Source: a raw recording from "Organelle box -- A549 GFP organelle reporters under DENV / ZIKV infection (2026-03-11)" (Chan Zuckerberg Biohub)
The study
Live A549 human lung adenocarcinoma cells, each well carrying one of six GFP-tagged organelle markers, are imaged every 6 h uninfected (two replicate wells) or infected with Dengue or Zika virus. For the LAMP1 marker there are 9 Dengue fields (well C2), 9 Zika fields (D2) and 17 uninfected fields (A2, B2).

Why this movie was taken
It is one field of Dengue well C2 in this survey of organelles under infection, not chosen for what it shows. Left: GFP-tagged LAMP1, a lysosome marker, spinning-disk confocal maximum projection that may not span the cells' whole depth. Right: label-free phase, one plane, reconstructed from brightfield. Four frames, at 0, 6, 12 and 18 h after the first; filming began a few hours after virus was added (exact delay and dose not given). 0.353 µm per pixel. No channel reports which cells are infected. Cells can move, divide or detach unseen between frames. Fluorescence is shown with gamma 0.7 and fixed contrast; the brightest parts can saturate. No bleaching, drift or focus correction was added. Fields of one well may overlap and are not independent replicates.

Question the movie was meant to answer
Do the amount, brightness or distribution of the LAMP1 signal, or the cells' shape and number, change over 18 h in the Dengue well, and does any change differ from the uninfected and Zika wells?

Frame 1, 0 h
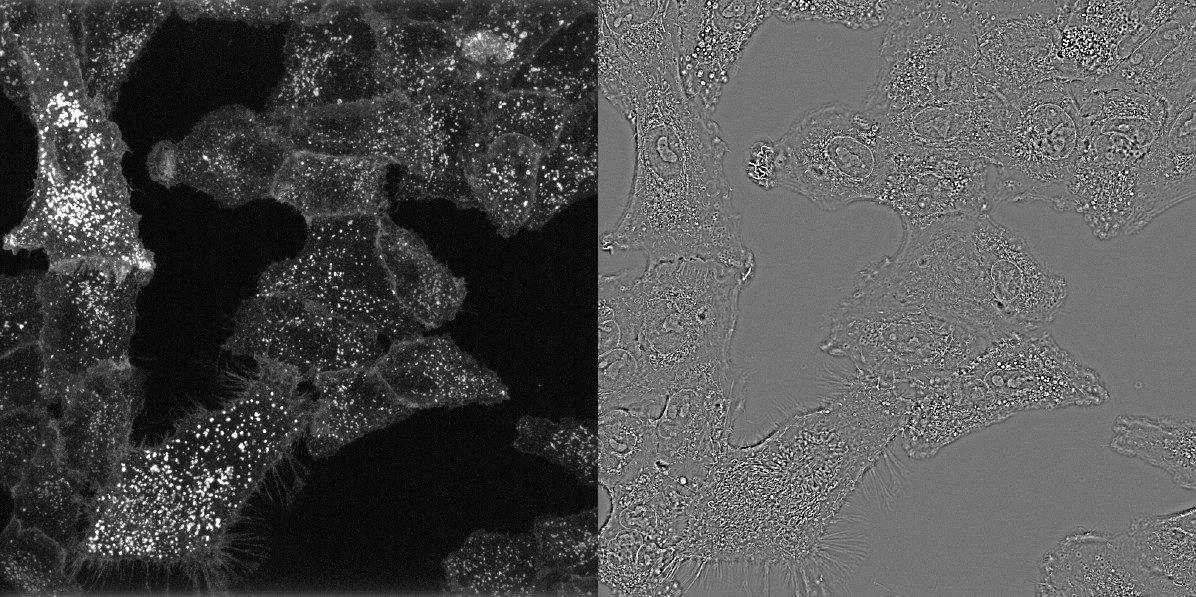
These A549 cells, a lung epithelial tumour line, each run a population of late endosomes and lysosomes: acidic compartments that digest endocytosed and autophagic cargo, move along microtubules, and carry LAMP1 in their membrane. New LAMP1 leaves the Golgi and reaches lysosomes mostly by way of the plasma membrane, with a direct route as well [PMC13193097]. From other work, Dengue virus enters by endocytosis, releases its genome from late endosomes and alters autophagy [PMC6321027], so infection might shift lysosome number, position or LAMP1 level.

A few hours after virus was added, the cells look healthy: they spread in connected patches with open substrate between, and most show an intact nucleus with nucleoli and granular cytoplasm. Discrete LAMP1 puncta fill the cytoplasm and largely spare the nuclei, loosely gathered beside the nucleus in some cells and scattered in others. Fainter LAMP1 signal traces cell borders and fine fibres at free edges, so some tagged protein sits at the surface. Two cells carry far brighter puncta, although saturation exaggerates their size. One is in interphase, with its lysosomes around the nucleus and out to the cell tips. The other is probably dividing: it has no nuclear outline, phase shows a radial array of short rods like the condensed chromosomes of prometaphase, and a fringe of retraction fibres lines its drawn-in margin. Uneven expression of the tag probably explains much of the brightness, but greater lysosomal load is possible; brightness cannot identify infected cells. This frame is the baseline, not a virus-free state.

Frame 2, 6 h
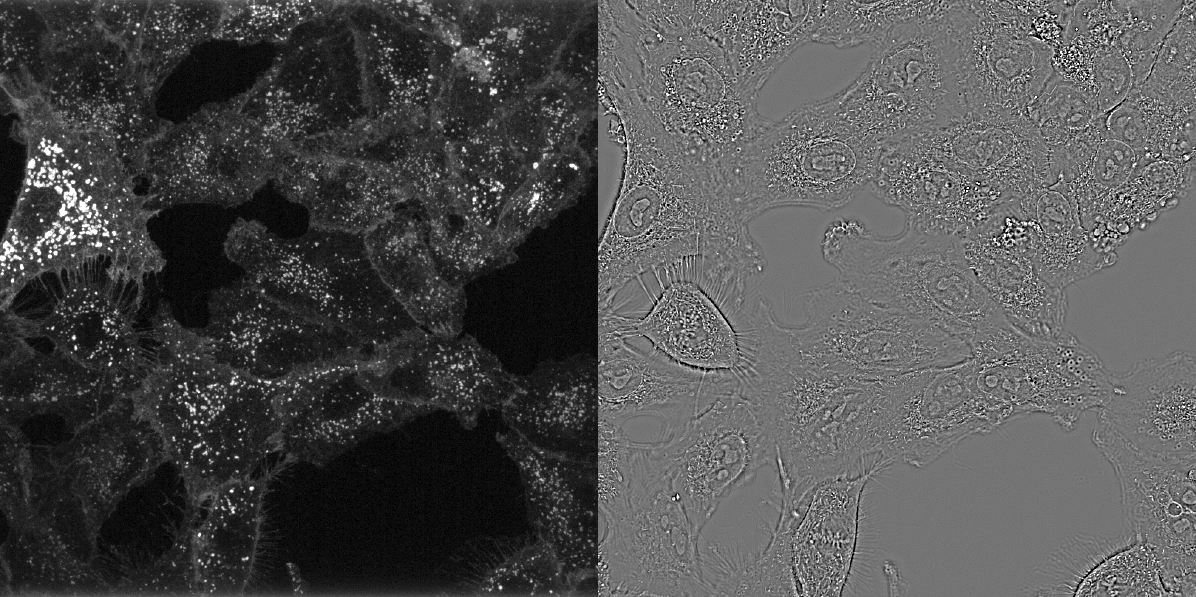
The A549 cells are dividing and spreading at the same time, raising cover from about three quarters to over four fifths of the field and joining the separate patches. Three cells have drawn in their margins, leaving LAMP1-outlined retraction fibres attached to neighbours or substrate, and they are in mitosis rather than detaching: one at the lower edge has its chromosomes lined up in a metaphase plate with a clear spindle zone on either side, and the other two hold condensed chromosomes that are not yet aligned. Their lysosomes are kept out of the chromosome region. Cells several hours into a Dengue exposure are therefore still cycling, though whether these particular cells are infected is unknown.

In the brightest interphase cell the lysosomes have left the cell tips and crowd around the nucleus; half of the bright signal now lies within about 7 µm of it, against about 11 µm at the start. Some appear as small rings, as expected when LAMP1 marks the limiting membrane of enlarged endolysosomes. The second very bright cell is no longer identifiable. Flat cells with moderately bright puncta now occupy its area, so it has probably finished mitosis and shared its lysosomes out, though identity across 6 h is uncertain. Ordinary LAMP1 puncta stand out about a fifth less above their surroundings, but uninfected cells dim just as much over the same interval, so this does not point to Dengue. No widespread cell death is evident.

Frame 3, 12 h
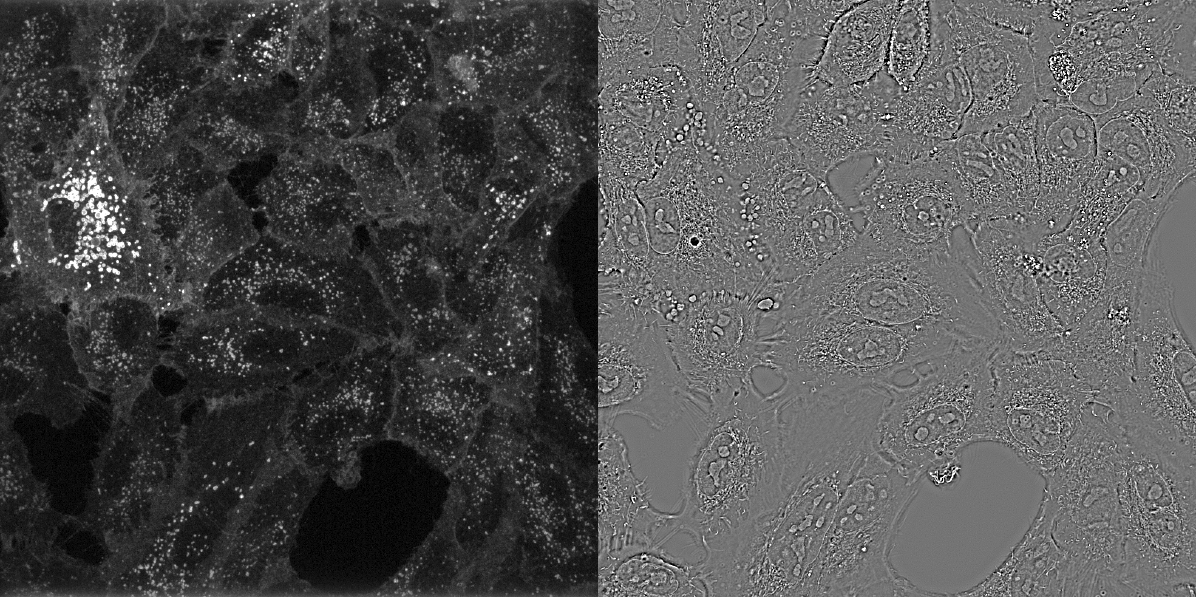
The A549 cells keep closing the sheet: those around the central gap have spread or moved until only small openings remain, and the large lower gap has shrunk to a smooth-edged hole. Division adds to this. Where the metaphase cell stood at the lower edge, two elongated cells with re-formed nuclei now lie side by side, very probably its daughters. The mitotic cell below the brightest cell is also gone; a flatter cell with a single interphase nucleus and few fibres occupies its place, so it has probably divided or left mitosis and re-spread. Another compact pair has appeared near the top, perhaps new daughters.

In the brightest cell, lysosomes are massed mainly on one side of the nucleus, about as close to it as before, and more show as LAMP1 rings around dark lumens, partly because fewer are saturated. Among them a dense body about 3 µm across lies inside a dim LAMP1 rim, probably one greatly enlarged endolysosome. Enlargement or fusion, perhaps from LAMP1 overexpression or undigested cargo, could produce this, and dynein could gather the lysosomes there. A string of small round bodies with little LAMP1 lines this cell's margin, perhaps surface blebs or shed vesicles, but its nucleus is intact. Most neighbours keep fine, scattered or loosely clustered puncta. One cell's state, already unusual at baseline, is weak evidence of a Dengue effect; widespread cell loss is not seen.

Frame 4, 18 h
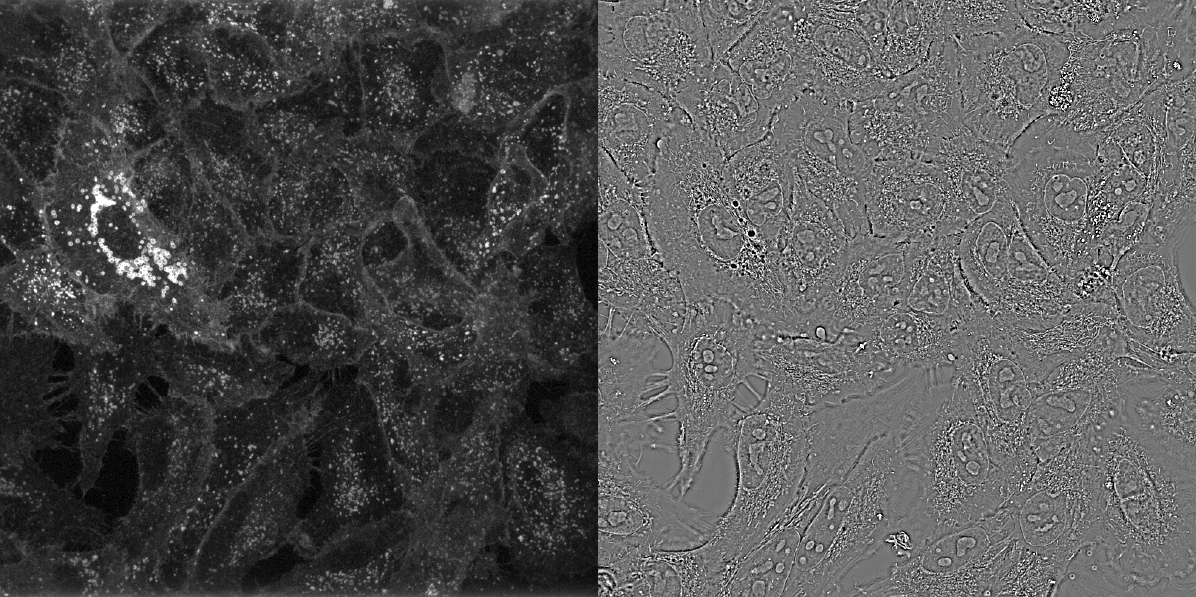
The A549 cells have nearly completed the sheet: neighbours have moved or spread over most of the large lower hole and closed the central openings, and roughly 40 to 45 nuclei are now visible where about 25 were at the start. Smaller gaps remain lower down, where retraction fibres and a tapered cell tail suggest that cells are still pulling and migrating. The compact pair near the top is no longer evident; flatter cells occupy its place, as re-spreading after division would produce, though identity is uncertain. More continuous LAMP1-marked borders probably reflect closer packing.

The brightest cell holds its lysosomes in an incomplete ring around the nucleus, with a large cluster at one end. Many are clear LAMP1 rings about 1.5 to 2 µm across with dark lumens, so the enlarged state persists, and several more dense bodies lie among or beside them; dynein-driven gathering and tethering could explain the pattern. The moderately bright neighbour probably moved in from the field's edge. Other cells keep fine, dispersed puncta that have dimmed steadily, to about 60% of their starting contrast. Uninfected fields lose about as much, so bleaching, focus or growth of the culture explains this better than Dengue. By 18 h neither widespread cell loss nor a lysosomal response specific to the Dengue well is evident.

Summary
A549 cells digest endocytosed and autophagic cargo in late endosomes and lysosomes, which carry LAMP1 in their membrane and move along microtubules. At 0 h the cells form patches with open substrate between them. Most hold discrete LAMP1 puncta, with weaker signal at the cell surface; two hold much brighter puncta, and one of these appears to be in prometaphase. By 6 h the patches have joined and three cells are in mitosis, one with a clear metaphase plate. By 12 h two elongated cells lie where the metaphase cell stood, and the sheet has closed most of its gaps. By 18 h the sheet is nearly complete and more crowded, through division, spreading and migration.

The brightest interphase cell pulls its lysosomes in from its tips to its nucleus mostly between 0 and 6 h and keeps them there to 18 h, many as LAMP1 rings around dark lumens, as enlarged endolysosomes would look. Most other cells keep scattered or loosely clustered puncta that dim steadily. Infection status is unknown throughout.

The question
Within this Dengue field several things change; none separates it from the uninfected and Zika fields examined. Cell cover rises from about 74% to 99%, and visible nuclei from about 25 to 40–45, with mitosis seen and no widespread rounding or loss. Cover also rises in a second Dengue field (62 to 93%), one Zika field (73 to 89%) and three uninfected fields (about 50 to 70%), which began sparser, so the rates cannot be compared fairly. Contrast of the brighter ordinary LAMP1 puncta falls to 59% of its start here and 57% in the second Dengue field, against 50–68% in uninfected fields and 71% in the Zika field; punctum density falls by no more than 13% in all. The dimming is therefore shared and probably reflects imaging or culture growth. Strong perinuclear clustering is limited here to one unusual cell, and very bright cells with clustered lysosomes also occur uninfected. With few fields per condition and no infection labels, a small effect, or one confined to a few infected cells, could be missed; the absence of damage does not show that infection failed.

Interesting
1. The brightest cell's lysosomes cluster around its nucleus and become conspicuous rings. Two equally bright cells in an uninfected well, probably daughters of one rounded bright cell, also keep their lysosomes beside the nucleus to 18 h, so clustering needs no virus; similarly clear rings were not evident in them. LAMP1 overexpression, undigested cargo or dynein-driven gathering could cause the pattern. Staining for viral antigen, measuring lysosomal pH and proteolysis, and comparing many bright uninfected cells would test it.

2. The second very bright cell at 0 h lacks a nuclear outline and shows radially arranged rods like condensed chromosomes; by 6 h moderately bright cells occupy its area. It was probably dividing and sharing its lysosomes between daughters. Mitosis is fairly secure, the identity of the daughters is not: the cells in its place hold less than half of its punctate signal, and saturation makes that comparison rough. A DNA marker and imaging every few minutes would show this.

3. A compact granular body with diffuse LAMP1 signal stays near the upper right in all four frames and becomes smaller. It could be a dead-cell remnant that neighbours carry or engulf. Its persistence is fairly secure, its nature is not. Viability and caspase dyes with z-stacks would distinguish these.

